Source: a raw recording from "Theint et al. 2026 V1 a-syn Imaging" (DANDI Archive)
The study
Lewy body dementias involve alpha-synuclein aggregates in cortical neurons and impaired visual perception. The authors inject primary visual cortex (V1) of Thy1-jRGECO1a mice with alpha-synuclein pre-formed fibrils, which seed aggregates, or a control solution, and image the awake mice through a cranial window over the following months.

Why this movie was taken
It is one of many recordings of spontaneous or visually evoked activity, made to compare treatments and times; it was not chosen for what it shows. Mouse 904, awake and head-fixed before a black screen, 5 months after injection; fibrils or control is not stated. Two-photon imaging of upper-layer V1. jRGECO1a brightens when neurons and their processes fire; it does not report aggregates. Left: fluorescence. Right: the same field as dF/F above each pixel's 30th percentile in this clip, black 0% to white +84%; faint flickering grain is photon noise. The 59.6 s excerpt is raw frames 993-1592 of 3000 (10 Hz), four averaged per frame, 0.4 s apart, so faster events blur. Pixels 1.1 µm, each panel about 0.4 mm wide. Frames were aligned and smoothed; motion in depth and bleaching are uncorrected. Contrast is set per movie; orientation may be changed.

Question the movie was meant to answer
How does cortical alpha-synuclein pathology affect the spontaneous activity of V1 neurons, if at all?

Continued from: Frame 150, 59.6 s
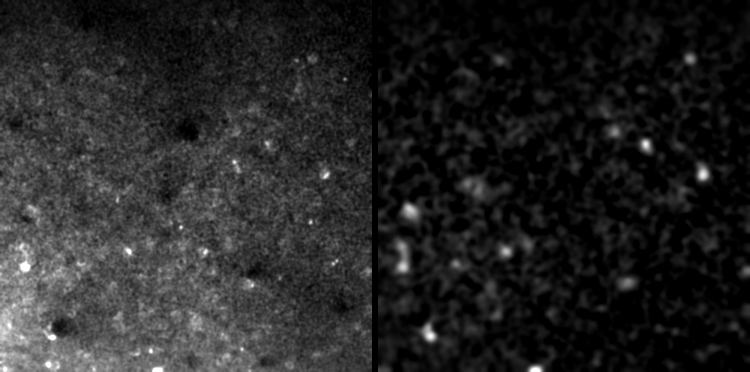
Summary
Upper-layer V1 pyramidal neurons fire spontaneously through recurrent connections, thalamic input and arousal. Spikes open calcium channels, jRGECO1a brightens, and pumps and exchangers then clear the calcium. In Thy1-jRGECO1a V1 neurons the signal halves in about 0.11 to 0.18 s (PMC6181368), so the falls within one or two frames seen here fit clearance. Activity was sparse: about two somata were strongly active in an average frame, and at most about eight. It was also staggered, yet not independent. Active cells clustered in time more than shuffled event times predict, and tended to be more numerous when the neuropil was brighter. The neuropil rose and fell across the whole field within a second, highest at 6.8 s and lowest at 46.4 s. Somata fell quiet with it at 12.4-13.2, 29.2, 42.4 and 46.0-46.8 s. Groups fired together at 4.4, 16.8, 47.6 and 59.2-59.6 s. One neuron in the brighter tissue recurred most strikingly: it was among three active neighbours at 16.8 s, burst at 21.6 and 25.6 s, and stayed bright for about two seconds from 47.6 s. Steady puncta stayed sharp during most field-wide changes. Clear tissue movement was confined to short episodes, mainly 7.2-7.6, 20.0-20.4, 22.8-23.6, 28.0-28.4 and 41.2-41.6 s.

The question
This movie does not answer how alpha-synuclein pathology affects spontaneous firing. It partly describes one mouse at 5 months: sparse, recurring events with weak coordination by field-wide input, best supported at 16.4-17.2, 21.2-26.0 and 47.6-49.6 s. The treatment is not stated, aggregates are not reported, and this clip contains no control. In other work, fibrils seeded from the striatum raised spontaneous activity in somatosensory cortex after nine months (PMC8643497), but sparse firing is also usual in healthy upper layers, so neither hyperactivity nor suppression can be inferred here. Movement at 41.2 s and the other episodes limits event sizes there. An answer needs motion-screened event rates and correlations across many fibril and control mice over time.

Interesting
1. One neuron bursts at 16.8, 21.6 and 25.6 s and then for about two seconds from 47.6 s. It may be strongly driven, or more excitable than its neighbours. Confident that the bursts recur, unsure why. Following it over months, with later phosphorylated alpha-synuclein staining in matched tissue, could test any link to pathology.

2. Neuropil and somata fall quiet together, as at 12.4-13.2 and 46.0-46.8 s, while puncta stay sharp, and the neuropil rises during the movement at 41.2-41.6 s. Shared input that follows arousal or body movement could do this. Moderate confidence in a neural cause, low in its source. Recording locomotion and pupil alongside a calcium-independent reference label would separate input from displacement.

3. Bright compact puncta recur in the same places, as at 0.0, 42.0 and 59.6 s. They could be indicator in lysosomes, which has been reported in these mouse lines (PMC6181368), autofluorescent lipofuscin or cut processes. Confident that they recur, unsure of their identity. Spectral imaging, and LAMP1 and phosphorylated alpha-synuclein staining in matched tissue, could identify them and show any link to pathology.

